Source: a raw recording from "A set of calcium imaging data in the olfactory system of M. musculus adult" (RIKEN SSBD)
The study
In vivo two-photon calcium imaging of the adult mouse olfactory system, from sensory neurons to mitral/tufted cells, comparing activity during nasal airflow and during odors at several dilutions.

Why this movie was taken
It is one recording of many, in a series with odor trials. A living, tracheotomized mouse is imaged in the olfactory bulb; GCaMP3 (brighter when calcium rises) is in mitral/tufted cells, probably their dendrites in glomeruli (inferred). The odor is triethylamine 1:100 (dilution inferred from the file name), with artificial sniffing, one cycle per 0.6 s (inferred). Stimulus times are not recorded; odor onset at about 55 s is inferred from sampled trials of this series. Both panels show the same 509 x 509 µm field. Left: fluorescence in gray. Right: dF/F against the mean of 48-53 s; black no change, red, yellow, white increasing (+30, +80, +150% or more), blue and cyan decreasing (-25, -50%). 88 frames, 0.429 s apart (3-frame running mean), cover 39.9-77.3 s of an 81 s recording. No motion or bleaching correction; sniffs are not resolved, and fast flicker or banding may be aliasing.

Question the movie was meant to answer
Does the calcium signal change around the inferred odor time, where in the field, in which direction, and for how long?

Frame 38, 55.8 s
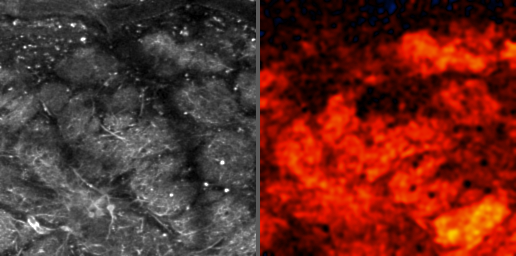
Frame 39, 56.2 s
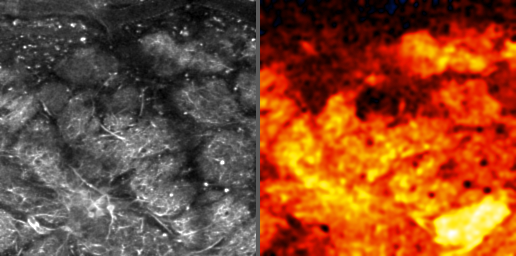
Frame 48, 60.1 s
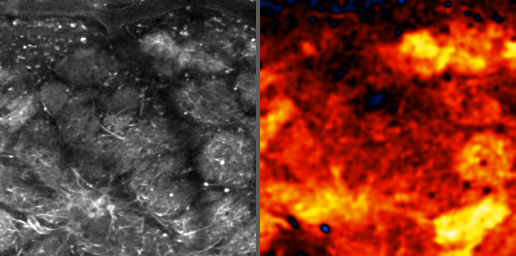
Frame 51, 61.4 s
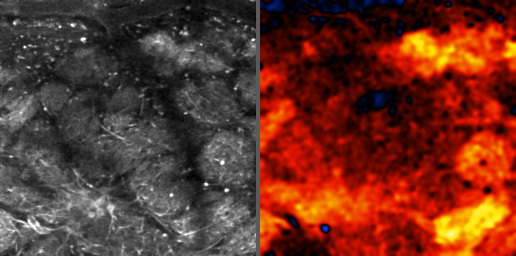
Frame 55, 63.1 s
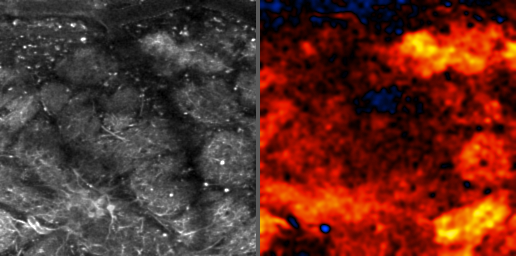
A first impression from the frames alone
The glomerulus that joins the odor response late also gains calcium when the strongest responders collapse, while its neighbour goes below rest. Seen: at 55.8 s the bright-spot glomerulus is weak while tissue at similar scan lines is already well raised. It peaks with or after the others and declines during the odor. It then rises again from about 22% to 32% at 67.8-68.7 s, as the near-corner glomerulus collapses. The adjacent glomerulus drops about 7-10% below reference at a sharp border and stays low for several seconds. Inference: a slow start plus an offset gain suggests one mechanism, such as inhibition that limits this glomerulus at onset and lifts at offset. A sensory input with slow odor kinetics is an alternative. Established: odor-off and inhibited responses occur in the glomerular layer, but the link between late onset and offset gain is suggested here by only one clear glomerulus.

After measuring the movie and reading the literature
One glomerulus brightens again when the smell ends
In one patch of a mouse's olfactory bulb, one glomerulus (a knot of nerve endings that processes smell) rises late and briefly brightens again as the strongest responders shut off about 12 s later, while its neighbour dips below rest; this happened in 3 of 3 recordings of one odor, but late rising did not in general predict which glomeruli brightened.

When a strong odor ends, most of this patch of mouse olfactory bulb falls silent, but one large round glomerulus, marked by a bright spot, brightens again while its neighbour drops below rest. This is seen in 3 of 3 trials of one odor in one field. The gain is 22 to 32%, 20 to 33% and 24 to 47%; the neighbour reaches -7, -15 and -10%; and the near-corner glomerulus falls to 3-6% over the same frames. The gain beats fluctuation during the odor in all three, though only just in the main movie (0.085 against 0.080).

The round glomerulus also rises late. Corrected for scan order and the running mean, it trails central tissue at every threshold tried, by 0.12-0.47 s. This is near or below one frame, so the sign is firmer than the size, and part of it is a slower rise rather than a later start. The published panels are averaged over three frames and lightly blurred. That would blunt these events, not create them. Aliased sniffs can add ripple but would not lock to odor offset three times. Lateral drift is small and borders are sharp; axial motion was not corrected.

Whether one cause links the late rise to the later gain is untested, and the one test available went mostly against a general rule. Over 268 tiles, latency and offset gain correlate at 0.34 (6.5% of shifted maps reach it), and at -0.21 once the round glomerulus, a low-left region and the left edge are removed. Of 12 regions, five gain at offset in at least one trial; only the round glomerulus (3 of 3) and the low-left region (2 of 3) are also consistently late. The upper-middle region gains in 3 of 3 and the upper-left in 2 of 3 without a consistent delay. Latency relates better to how long activity lingers (0.42, 0.6%). I infer slow input that outlasts a faster brake. Input kinetics alone, or a flow change at the valve, remain open; they need sensory imaging, a blank trial and varied odor duration.

OFF and inhibited glomeruli are known (PMC3578271), as are post-odor activation by pressure change (PMC6768483), glomerulus-specific latency (PMC6397951) and diverse glutamate input (PMC8059884). What is left as new is the combination in one glomerulus and its neighbour, which I did not find in the passages read. The source paper could not be read. This is a repeatable case of a known kind with an unproven link.

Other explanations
1. Sensory kinetics alone, no bulb inhibition (about 20%): receptor neurons with saturating or non-monotonic responses fire more as a strong odor falls. For: PMC8059884 found suppression in M/T cells nearly always matched in glutamate input. Against: high affinity would predict an early start.

2. Mechanical response to a flow or pressure change at valve closure (about 20%). For: PMC6768483 ties post-odor glomerular activation to pressure change; gains in the upper-middle region, which barely responds to odor, fit this. Against: adjacent glomeruli with opposite signs and a dip of several seconds need glomerulus-specific mechanics; that paper saw it in lateral, not dorsal, bulb. Needs a blank trial.

3. Release from inhibition as one cause of both late start and gain, as first proposed (about 10%). For: BS and low-left. Against: the map-wide relation disappears or reverses without the three regions, and two regions gain without being late.

4. Imaging or processing artefact: axial motion, haze, hemodynamics, averaging, aliasing (about 5%). Averaging blunts a gain and cannot create one lasting 3-4 frames; sniff aliasing does make ripple of nearly this size in the main movie (0.080 against 0.085) but would not lock to offset in 3 of 3 trials. Sharp borders and opposite signs argue against motion; bright spots share no sign.

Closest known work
Nearest: PMC3578271 (passages read): mouse juxtaglomerular cells and glomeruli with OFF responses; cell OFF responses follow stimulus duration; 2% of 91 responding glomerular regions OFF, 11% inhibited. Same: calcium rise at offset in a glomerulus. Left as new: a second rise in a glomerulus already responding, with slow onset and an undershooting neighbour.

PMC6768483 (passages read): glomeruli responding after odor removal, tied to pressure change. Same: offset gain. Differs: sensory terminals, lateral bulb, mainly low concentration.

PMC6397951 (passages read): glomerulus-specific onset latency across about 150 ms; some glomeruli stay active after odor or peak long after offset. Differs: juxtaglomerular cells; no offset gain linked to latency in the passages read.

PMC8059884 (passages read): glutamate input to M/T cells varies in latency, facilitation, suppression and slow return. Differs: no paired offset pattern in the passages read.

PMC3610170 (passages read): apparent M/T offset responses from sniff bursts in awake mice. Differs: sniffing is artificial here (inferred). PMC7073388 and PMC9352350 (passages read): nothing matching.

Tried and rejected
Rejected: lateral drift (under 0.5 px from the reference image); scan order and the 3-frame mean as causes of the late rise; region placement (5 px moves); color decoding error (gray panel, same signs); a general latency-to-gain rule.

Against my reading or unsettled: main-movie gain only just beats ripple during the odor, and low-left in that movie does not; the left edge gains in 1 of 3 trials by this test; upper-middle and upper-left gain without a consistent delay; within BS the gain pattern does not follow the odor pattern (rho 0.19 and -0.30); latency is unreliable for weak regions; axial motion judged only indirectly. No searches were left at a check.

